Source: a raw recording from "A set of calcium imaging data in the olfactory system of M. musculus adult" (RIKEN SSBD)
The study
A collection of two-photon GCaMP recordings from olfactory sensory neurons and from mitral/tufted cell dendrites in living adult mice, with nasal airflow controlled. Series vary airflow rate, odor, dilution, and periodic versus continuous airflow; each movie is one trial.

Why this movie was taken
It is one trial of a concentration series in a tracheotomized mouse expressing GCaMP3, taken to be in mitral/tufted dendrites in bulb glomeruli (inferred). The odor is a mixture containing acetophenone, 1:2700 (from the file label; proportions unknown; "Gua" in the file name is not explained). Artificial sniffing is about one cycle per 0.6 s (inferred). Odor onset is not recorded; about 55 s is inferred from other sampled trials. Both panels show the same 509 x 24 µm strip, 0.66 µm per pixel. Top: fluorescence (gray). Bottom: dF/F against the mean of 48-53 s: black no change, red +30%, yellow +80%, white +150% or more (clipped), blue -25%, cyan -50%. 207 frames, 0.106 s apart, each the mean of 3 scans, cover 48.0-69.8 s of a 73 s recording. There is no motion or bleaching correction, and dF/F is blurred by 4 µm, so movement or drift can mimic signal.

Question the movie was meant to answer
Does calcium signal in this strip change around presentation of the mixture at this dilution, and if so where, when and in which direction?

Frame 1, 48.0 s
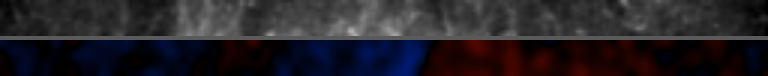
Mitral and tufted cells are the output neurons of the olfactory bulb, and this strip probably crosses their apical dendrites in several glomeruli. Each glomerulus pools axons from sensory neurons sharing one odorant receptor. Their glutamate, directly and through external tufted cells, depolarizes the tufts, while periglomerular interneurons restrain both the axon terminals and the tufts. GCaMP3 reports the resulting dendritic calcium, but it responds over hundreds of milliseconds and so smooths fast spiking. Because the trachea is cannulated, nasal airflow is set by the experimenter; airflow alone can drive some sensory neurons mechanically. The trial asks which glomeruli the diluted mixture excites or suppresses.

The network is now in its pre-odor state, and its activity is uneven. Fine fluorescent processes fill the strip, densest near the middle, as expected of dendritic neuropil. A stretch roughly 100 µm long there sits modestly below its own 48-53 s mean, while the tissue just beyond a sharp border sits slightly above. That length suits one mouse glomerulus, so the border probably separates units at different points of ongoing, perhaps sniff-locked, activity. A single frame cannot establish rhythm, and tissue movement could contribute. Brightness itself also reflects GCaMP3 expression and dendrite density, so the brightest neuropil need not be the most active.

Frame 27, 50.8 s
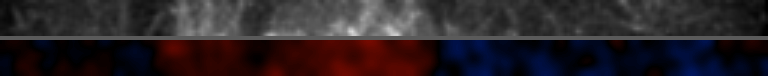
The mitral and tufted tufts are still in baseline activity, and their calcium beats without odor about once every 0.6 s, the presumed sniff period. The dense middle unit peaks near 48.3, 48.9, 49.6 and 50.1 s and again now, swinging roughly 8% either side of its mean. The smaller bright tuft next to it rises and falls with it. The tissue beyond the sharp border keeps the same period but peaks about 0.2 s before the middle unit, or equally about 0.4 s after it. The two sides are therefore nearly opposite without being mirror images: around 50.3 s the far side of the border is low while the middle unit is near its mean.

A timing difference held across a fixed border strengthens the reading of separate glomeruli. Airflow probably drives them: sniff-locked activity of sensory neurons without odor is attributed at least partly to mechanical sensing (PMC7378796), and glomeruli can peak at different sniff phases. Unequal input latency or interglomerular inhibition could produce the offset. The processes barely shift sideways, which argues against lateral movement but not airflow-linked focus changes. The dim neuropil on the other side of the small tuft has almost no beat. These modest swings are the background that any odor response must exceed.

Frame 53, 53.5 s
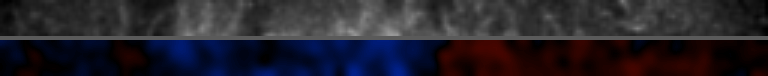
The tufts are still in baseline, keeping the same 0.6 s beat, with no sustained excitation or suppression that would suggest odor. The middle unit and the smaller bright tuft peak together near 51.4, 51.9, 52.5 and 53.1 s and are low again now. The tissue beyond the border peaks near 51.7, 52.3 and 52.9 s and is raised again now.

The offset between the two sides has now held for about nine beats, with the far side leading by a little over 0.2 s. At 52.1 s the far tissue is low while the middle unit is only slightly below its mean, so the two sides are not mirror images. Such a steady timing difference favors input arriving at different phases of the airflow cycle over simple mutual inhibition, though inhibition may contribute. In a repeating cycle, a lead of 0.2 s cannot be told from a lag of 0.4 s, so the order of drive within one sniff stays open. The dim neuropil next to the small tuft shows only about 1% of rhythmic swing, so this rhythm is not shared by all the neuropil.

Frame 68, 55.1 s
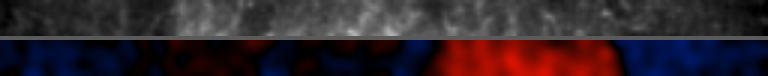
The network probably begins its odor response here, with one glomerulus breaking out of the baseline beat. Through 54.9 s all units keep their rhythm: the middle unit and small tuft peak near 53.7, 54.3 and 54.9 s, the tissue beyond the border near 54.1 and 54.7 s. That tissue is at its usual low point, about 5% below its mean, at 55.0 s; within 0.1 s the tufts across about 120 µm are up roughly 20%, more than twice the height of its earlier beats. The timing fits the inferred onset, though one frame cannot show that the rise will last.

Such a rise, filling one glomerulus-sized unit and stopping at both edges, suggests sensory axons carrying one receptor type releasing glutamate onto their shared tufts. The dendrites stay in place, so lateral movement is an unlikely cause.

The tissue past the far edge stays low, so what I treated as one unit beyond the border is at least two, which until now beat together. That dip, like those on the opposite side, remains within baseline range and does not yet demonstrate lateral inhibition.

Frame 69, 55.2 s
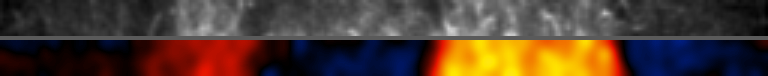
The odor response is now growing in the first glomerulus and recruiting a second. In about 0.1 s, dendritic calcium in the first climbs from roughly 20% to nearly 70% above baseline, and its fine processes brighten in place. The borders barely move, so the same tufts are being driven harder rather than activity spreading into neighbours. Such a steep rise through a slow indicator suggests many mitral and tufted cells firing nearly together on shared sensory input, probably amplified by external tufted cells.

The small bright tuft, close to its mean a moment ago, jumps to about 20-25% throughout. The middle unit between them goes slightly low, so the small tuft, which beat in step with it during baseline, is now decoupled and probably a separate glomerulus. Its later rise could reflect lower receptor sensitivity or its own sniff phase. The low calcium in the middle unit and past the far edge fits lateral inhibition but still does not exceed baseline dips.

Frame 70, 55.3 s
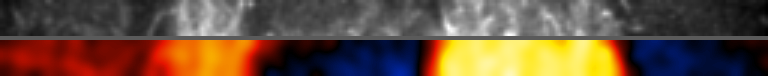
The odor response is recruiting a third territory while the two active glomeruli keep climbing. The dim neuropil on the far side of the small tuft, near its mean a moment ago, now rises about 20% along its whole length. This is its first coherent rise, after almost no beat in baseline, but one frame cannot show that it will last. The small tuft reaches about 55%, and the first glomerulus just over 100%.

These onsets, staggered by about 0.1 s, fall within less than one 0.6 s sniff. They could reflect differences in receptor affinity or input strength, but another trial at 1:300 shows the same order and steps, so a fixed latency for each glomerulus is at least as likely. A signal spreading through the tissue is unlikely, because the middle unit between the active glomeruli stays slightly low. The dips also argue against a field-wide focus change.

The tissue past the far edge is about 6% low at a moment when its 0.6 s rhythm was due to peak. It has therefore missed a beat as its neighbour became active, which hints at suppression although the level is still within the baseline range.

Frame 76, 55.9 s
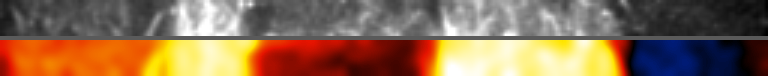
The odor response is now sustained in three glomerular territories, while the middle unit first loses a beat and then joins. The first glomerulus reaches about 135% near 55.7 s and then eases slightly, perhaps as adaptation and inhibition balance sensory drive or as the indicator nears its ceiling. The small tuft jumps to about 80% by 55.4 s and climbs to nearly 120%. The dim territory beyond it reaches roughly 40-50% and holds, so its rise was no single-frame fluctuation.

The middle unit was due to peak near 55.5 s on its airflow rhythm, but it stays about 3% low, so its ordinary beat is suppressed or its airflow drive is briefly interrupted. Between 55.7 and 55.9 s it then rises to about 15%, already above any baseline beat and ahead of its old schedule, which makes odor input arriving roughly one sniff after the first glomerulus began the likelier cause. Its earlier warming beside the small tuft may be blurred light from that neighbour.

The tissue past the far edge stays low for more than one sniff and sinks to about 12% near 55.6 s, below its baseline troughs of about 8%. That makes suppression more plausible, though the dip remains shallow.

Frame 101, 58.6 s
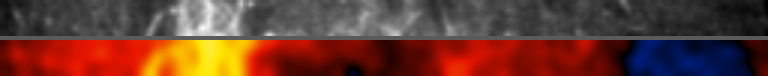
The odor-driven glomeruli now beat with every sniff, and their responses diverge: the first glomerulus loses most of its calcium while the small tuft keeps most of its own. The first steps down with each 0.6 s cycle, peaking near 120% at 56.3 s, 90% at 56.9 s, 65% at 57.5 s and 50% at 58.1 s, and it is in a trough near 20% now. The small tuft cycles between about 75% and 120%, and the dim territory beside it subsides from nearly 60% to about 25%. Waning odor delivery alone would not readily explain such unequal decay. The first glomerulus's sensory neurons probably adapt, as in prolonged-odor work where bulb responses fell but nerve stimulation still worked (PMC4585128); presynaptic feedback is an alternative.

The middle unit beats between about 10% and 35%, with equal peaks from 56.5 s. It and the small tuft now peak together about 0.2 s earlier in the cycle than before odor, so these are not larger versions of the old airflow beats. In other work mitral cells advance their phase when odor excites them (PMC7378796), though these dendrites cannot be assigned to a cell type.

The tissue past the far edge averages about 7% low but eases almost to its mean at 57.8 and 58.4 s. Suppression remains plausible; slow focus drift remains possible.

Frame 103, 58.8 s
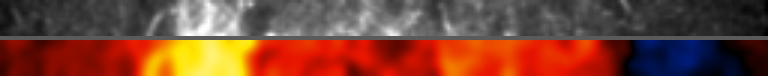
The odor-driven glomeruli receive a fresh pulse of excitation, probably from the next artificial sniff, and they take it up in sequence. Calcium in the first glomerulus climbs from about 20% to 33% within 0.1 s, then nearly levels off. The small tuft rises from about 75% to roughly 95%. The middle unit stays near 12% while the first glomerulus climbs, then jumps to about 25%. In this cycle, then, the middle unit lags by about 0.1 s, probably because its sensory input is weaker or later, although delayed inhibition could also hold it back.

The first glomerulus recovers only part of its previous peak of about 50%, so its low value at 58.6 s was partly a trough between sniffs, on top of a real decline.

The dim territory instead falls to about 17%, so it is either on a different sniff phase or simply still decaying. These opposite changes argue against a field-wide focus shift. The tissue past the far edge stays about 6-8% low, with no deepening as its neighbour rises.

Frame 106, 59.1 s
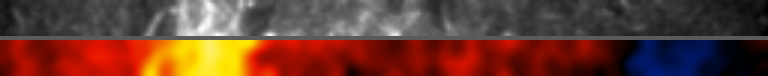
The glomeruli are coming down from that sniff's excitation, again in sequence, while the dim territory beyond the small tuft has risen in antiphase to the first glomerulus. The first glomerulus goes first, easing from about 36% at 58.8 s to roughly 23% by 59.0 s and 16% now. The middle unit peaks at 33% near 58.9 s, is still near 30% at 59.0 s, then drops by almost half within 0.1 s. It therefore trails on the way down as it did on the way up, which fits later sensory input better than a brief inhibitory delay at onset.

The dim territory climbs from about 17% to 24% and levels off, so its earlier fall was probably a phase-shifted trough rather than simple decay. The small tuft peaks near 105% with the middle unit and falls to about 85%, so its cells also follow the sniff, on a high plateau that may mean strong input keeps them firing between sniffs.

The tissue past the far edge eases from 6% to about 3% low at 58.9-59.0 s and returns to 7%. Its low level thus carries a weak beat of its own, much smaller than before odor.

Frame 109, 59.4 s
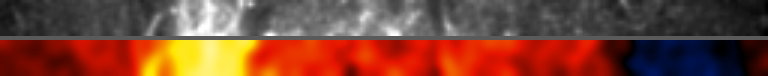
The glomeruli take up the next sniff in the same order as the last, so the lag between them is a repeatable property of the circuit. All three excited units bottom out near 59.2 s, the middle unit at about 10% above its mean. The first glomerulus then climbs from 15% to about 28% at 59.3 s, while the middle unit has only reached about 16%; the middle unit jumps to about 32% at 59.4 s. Each rise comes about 0.6 s after its previous one, matching the presumed sniff. A consistently later or weaker sensory drive to the middle unit remains the likeliest cause.

The small tuft dips to about 70%, then recovers to nearly 100%. The dim territory falls from about 23% to 18% as the others rise, repeating its antiphase.

The tissue past the far edge is lowest, about 10% below its mean, during its neighbour's trough and eases to 5% as that neighbour rises. That gives no support to fast, sniff-by-sniff inhibition from that neighbour, though slower suppression remains possible.

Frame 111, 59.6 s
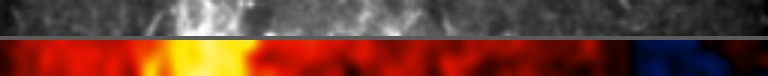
The glomeruli leave this sniff's peak in the same staggered order, so their relative timing has now held through both rise and fall over two cycles. The first glomerulus slips from about 28% at 59.4 s to 20% at 59.5 s and 14% now. The middle unit stays near 30% until 59.5 s, then begins to fall. The small tuft holds near 98% and is only starting to drop, so it keeps time with the middle unit rather than with the first glomerulus.

The dim territory beyond the small tuft climbs through both steps, from about 18% to 25%, roughly 0.6 s after its last high. It peaks nearly half a cycle after the first glomerulus and close to 0.2 s after the middle unit. Its sensory input probably arrives later in the cycle, or its tufts fire only once early inhibition fades. In other work the timing of inhalation-linked glutamate input varies between glomeruli (PMC8059884), so input alone could explain the order.

The tissue past the far edge eases to about 3-5% low at this phase, within its own weak beat. Its slower suppression does not follow the decline of its excited neighbour.

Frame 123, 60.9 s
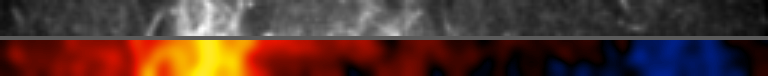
The first glomerulus is losing its sniff-driven excitation, while the middle unit keeps its rhythm almost undiminished. The first glomerulus peaks at about 20% at 60.0 s and 15% at 60.6 s, and now sits near baseline. The middle unit still peaks at about 37% at 60.1 s and 32% at 60.7 s and falls to about 10% between. Its beat is about half as large again as before odor and still comes roughly 0.2 s earlier in the cycle, so odor input, not the old airflow drive alone, is probably sustaining it. The first glomerulus's odor drive is therefore adapting while odor still reaches other receptors; it keeps its lead, already rising at 59.9 and 60.6 s before the middle unit peaks.

The small tuft still cycles between about 70% and 100%, so the two strongest responders have truly diverged. The dim territory peaks near 60.3 s, as the middle unit falls.

The tissue past the far edge eases to 1-4% low near the middle unit's peaks and sinks to about 10% between. It stays low on average although its excited neighbour has faded, which weakens inhibition from that glomerulus as the cause and leaves slow drift possible.

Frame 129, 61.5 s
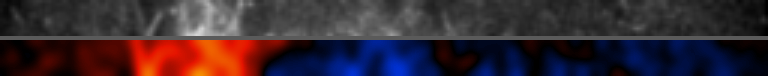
The glomeruli now lose drive together, probably because odor delivery is ending or the airflow is changing, though neither is recorded. The first glomerulus still rises to about 7% at 61.1-61.2 s, roughly on its sniff schedule, then drops to or slightly below its mean. The middle unit, due to peak near 61.3 s, skips that beat and sinks steadily from about 13% above to 8% below baseline, lowest near the sharp border. Losing its beat along with the odor response supports odor as what sustained those peaks. Its low state could be post-odor inhibition, but it resembles its pre-odor dips.

The small tuft stays at 60-70% until 61.3 s with only a faint beat, then falls to about 40%, and the dim territory beside it subsides from about 17% to 6%.

The tissue past the far edge climbs to slightly above its mean by 61.2-61.3 s, exactly when its pre-odor rhythm predicts a peak, then eases slightly low. Continuing airflow would explain that beat. This release argues against steady focus drift and fits suppression that lifts as odor drive wanes.

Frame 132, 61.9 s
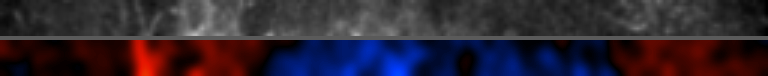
The small tuft's odor-driven excitation is collapsing, while the tissue past the far edge of the first glomerulus takes another airflow beat. Calcium in the small tuft falls from about 40% to 25%, then 17%, and is now only about 10% up across most of its width, with no sniff rebound. A decay this quick and uninterrupted suggests that sensory glutamate release has nearly stopped and the dendrites are clearing residual calcium. A narrow band of thin processes at its outer edge holds near 25-30%, perhaps dendrites that are still driven or slower to clear.

The far tissue starts to rise in patches at 61.7 s and fills up to its border at 8-10% now. That comes about 0.6 s after its last high and on its pre-odor schedule, so airflow is probably continuing while odor drive fades. It could include rebound from suppression, but the size does not exceed baseline beats by more than a percent or two.

The middle unit stays 10-15% low and the first glomerulus slightly low, so these opposite changes argue against a field-wide focus shift.

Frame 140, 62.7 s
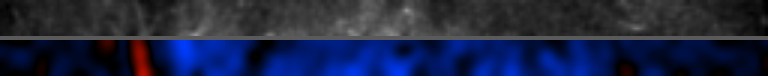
The odor response is giving way to an undershoot, and the sniff rhythm now persists mainly past the first glomerulus's far edge. Calcium in the small tuft crosses its baseline by about 62.1 s and sinks to roughly 16% below it, lowest at its outer side. The dim territory settles near or slightly below its mean.

The far tissue is raised until 62.0 s, low at 62.2 s, raised at 62.4-62.6 s and low again now. That 0.6 s cycle keeps its pre-odor timing, so airflow continues while odor drive has ended. The middle unit nevertheless stays 12-15% low for more than a second with hardly a beat, unlike its brief pre-odor dips. Lingering periglomerular inhibition or desensitized sensory input could explain both undershoots; bleaching or focus drift may deepen them, but would not produce the far tissue's rhythm.

The band beside the small tuft narrows onto one thin process, still about 20% up without cycling. That process could not be seen before odor, and the surrounding tissue has slid sideways by less than half a micrometre, too little to bring it into view. It is probably a neurite that odor filled with calcium and that clears slowly; a local change of focus is the alternative.

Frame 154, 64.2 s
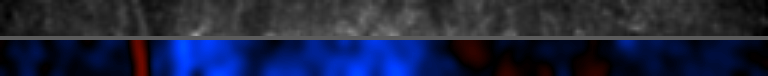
The network is returning to its pre-odor beat, now on a lowered baseline in the units that had been excited. The first glomerulus comes up from about 10% low to near its mean at 63.6 s, dips at 64.0 s and is back at its mean now. The middle unit does the reverse, least depressed at 63.2 and 63.9 s and about 15% low at 63.6 s and now. Both have resumed the 0.6 s rhythm at their pre-odor phases, with the first glomerulus leading by a little over 0.2 s, so the earlier timing seen during odor has gone. Continuing airflow probably drives both units again, at about half the middle unit's pre-odor amplitude. The far tissue has kept its beat throughout, high near 63.0, 63.6 and 64.2 s and low near 63.4 and 64.0 s.

The small tuft stays about 20% low with hardly any beat, perhaps because its strongly used sensory terminals remain desensitized or inhibited. Bleaching or focus drift could also produce such a steady deficit. The thin process beside it dims slowly without cycling and stays in place, which fits calcium clearing slowly from one neurite better than sideways displacement.

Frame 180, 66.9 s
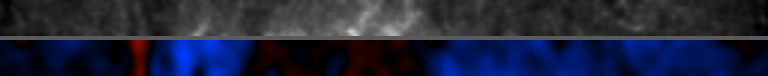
The middle unit's mitral and tufted dendrites are coming out of their post-odor undershoot beat by beat, while ongoing airflow probably keeps the glomeruli alternating. The middle unit peaks every 0.6 s, at about 5% below its mean near 64.5 s, 4% below near 65.1 s, 2% below near 65.7 s and 3% above at 66.3 s, its first return above the mean since about 61 s; it is at another small peak now. Its troughs become shallower too, from about 16% to 10%. This recovery fits inhibition or sensory desensitization that wears off over several seconds, and makes bleaching an unlikely main cause there.

The first glomerulus moves nearly oppositely on the same period. Its peaks climb to about 5% near 64.8 s and then decline beat by beat to about 3% below its mean at 66.6 s, and it is about 10% low now in its trough. The far tissue keeps time with it, which reproduces the pre-odor opposition across the sharp border.

The small tuft stays 15-20% low with only a faint beat. Its longer deficit could reflect its prolonged odor drive. The thin process beside it keeps fading slowly.

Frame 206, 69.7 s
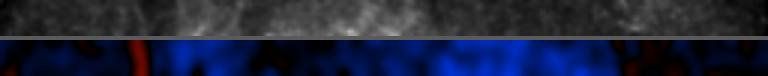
The middle unit's dendrites have regained their pre-odor beat. They peak about 6-9% above their mean near 67.4, 68.0, 68.7 and 69.3 s, with troughs 7-10% below, matching the pre-odor swing and its timing, and are now in a trough about 5% low. The far tissue also cycles every 0.6 s, peaking near 67.3, 67.9, 68.5 and 69.0 s, a little over 0.2 s before the middle unit, so continuing airflow probably still drives these glomeruli at different phases. The middle unit's recovery confirms that its undershoot was reversible, not field-wide bleaching.

The first glomerulus no longer follows the far tissue: it sinks from about 5-10% to 14% low and its beat nearly vanishes. A deficit growing this long after odor fits recovery from adaptation poorly; renewed inhibition, weaker airflow drive or local focus drift could explain it. The small tuft is still about 11% low on average but has regained about half of its pre-odor beat, cycling between 6% and 15% low and peaking about 0.1 s ahead of the middle unit, with which it was in step before odor. Its recovery is therefore under way but incomplete.

The trial thus shows localized, unequal excitation from about 55 to 62 s; suppression and lasting undershoots are less secure.

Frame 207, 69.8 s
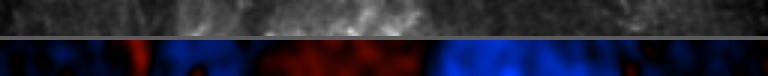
The middle unit's mitral and tufted dendrites take another beat of excitation as the record ends, probably from continuing airflow. Calcium goes from about 5% below its mean to 7% above within 0.1 s, along most of the unit's length and up to the sharp border. Such a quick, unit-wide step resembles this glomerulus's upstrokes during odor, though smaller, and suggests shared sensory input reaching many tufts together. It comes one 0.6 s cycle after the last beat, which began near 69.1 s, and on the pre-odor schedule.

The small tuft also rises, from about 11% to 7% below its mean, so it follows the airflow again from a lowered level. The far tissue stays 1-2% below its mean, just past its own peak, keeping its different phase. The first glomerulus stays about 14% low without following, so airflow-linked activity has returned unevenly, and the record ends before showing whether the first glomerulus and small tuft recover fully.

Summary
Sensory axons sharing one receptor excite mitral and tufted dendrites in each glomerulus, while local interneurons restrain them; GCaMP3 reports the dendritic calcium. Before odor, most units beat every 0.6 s by about 8%, probably driven by airflow: the first glomerulus and the tissue past its far edge peak together, a little over 0.2 s before the middle unit and small tuft. At 55.1 s the first glomerulus broke out and reached about 135% by 55.7 s. The small tuft followed from 55.2 s, reaching nearly 120%, and the dim territory beside it from 55.3 s, reaching 40-60%. The middle unit missed its beat at 55.5 s, then rose, cycling between 10% and 35% from 56.5 s. During odor the middle unit and small tuft peaked about 0.2 s earlier in the cycle than before, 0.1 s after the first glomerulus, with the dim territory later still. The first glomerulus stepped down with each sniff to baseline by 60.9 s, whereas the small tuft stayed high until 61.3 s and collapsed by 62.1 s. Undershoots followed. The middle unit regained its pre-odor beat by 66-69 s; the small tuft recovered partly, and the first glomerulus ended about 14% low and almost without a beat.

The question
Yes: calcium changes locally and in both directions, but the movie answers only partly. Excitation is clear. It begins at 55.1-55.3 s in the first glomerulus, small tuft and dim territory, far above baseline beats, and ends by about 62 s (frames at 55.3, 59.4 and 61.9 s). The middle unit's 30-35% peaks are weaker, but their new timing and size mark them as odor-driven. The tissue past the far edge misses its beat at 55.3 s, reaches troughs of 12-13% against 8% before odor, and averages 6-9% low until about 61 s. That suggests suppression, though it is shallow. In one companion trial at 1:300 the middle unit starts about 0.1 s sooner and reaches 80-90%, the first glomerulus fades faster, and the far tissue is low for under a second. This is consistent with dose dependence, but with one trial at each dilution, no air-only control and inferred odor timing, it cannot be proved. Later undershoots could include focus drift.

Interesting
1. The two strongest responders diverge: the first glomerulus fades by 60.9 s while the small tuft still cycles at 70-100%. This could mean receptor-specific adaptation, as adaptation outside the bulb has been reported (PMC4585128), different presynaptic inhibition, or different mixture components. The divergence is secure and recurs at 1:300; its cause is not known. Test single components while imaging sensory axon terminals and blocking GABA-B receptors.

2. Odor retimes the sniff beat. The middle unit and small tuft advance by about 0.2 s, the first glomerulus by less than 0.1 s, and the middle unit later returns to its old phase. The retiming is secure, since the far tissue serves as a nearly steady clock and the same shift occurs at 1:300. Mitral cells advance their phase during odor excitation in other work (PMC7378796), but odor and airflow input could simply arrive at different phases. Test with recorded airflow phase, faster imaging and separately labelled mitral and tufted cells.

3. The far tissue's low state outlasts the first glomerulus's response, so inhibition from that neighbour alone explains it poorly. Reduced sensory input is a good candidate, since suppressed mitral and tufted calcium is nearly always matched by suppressed glutamate input in other work (PMC8059884). Confidence is low. Test with glutamate imaging, repeats and a calcium-insensitive reference dye.

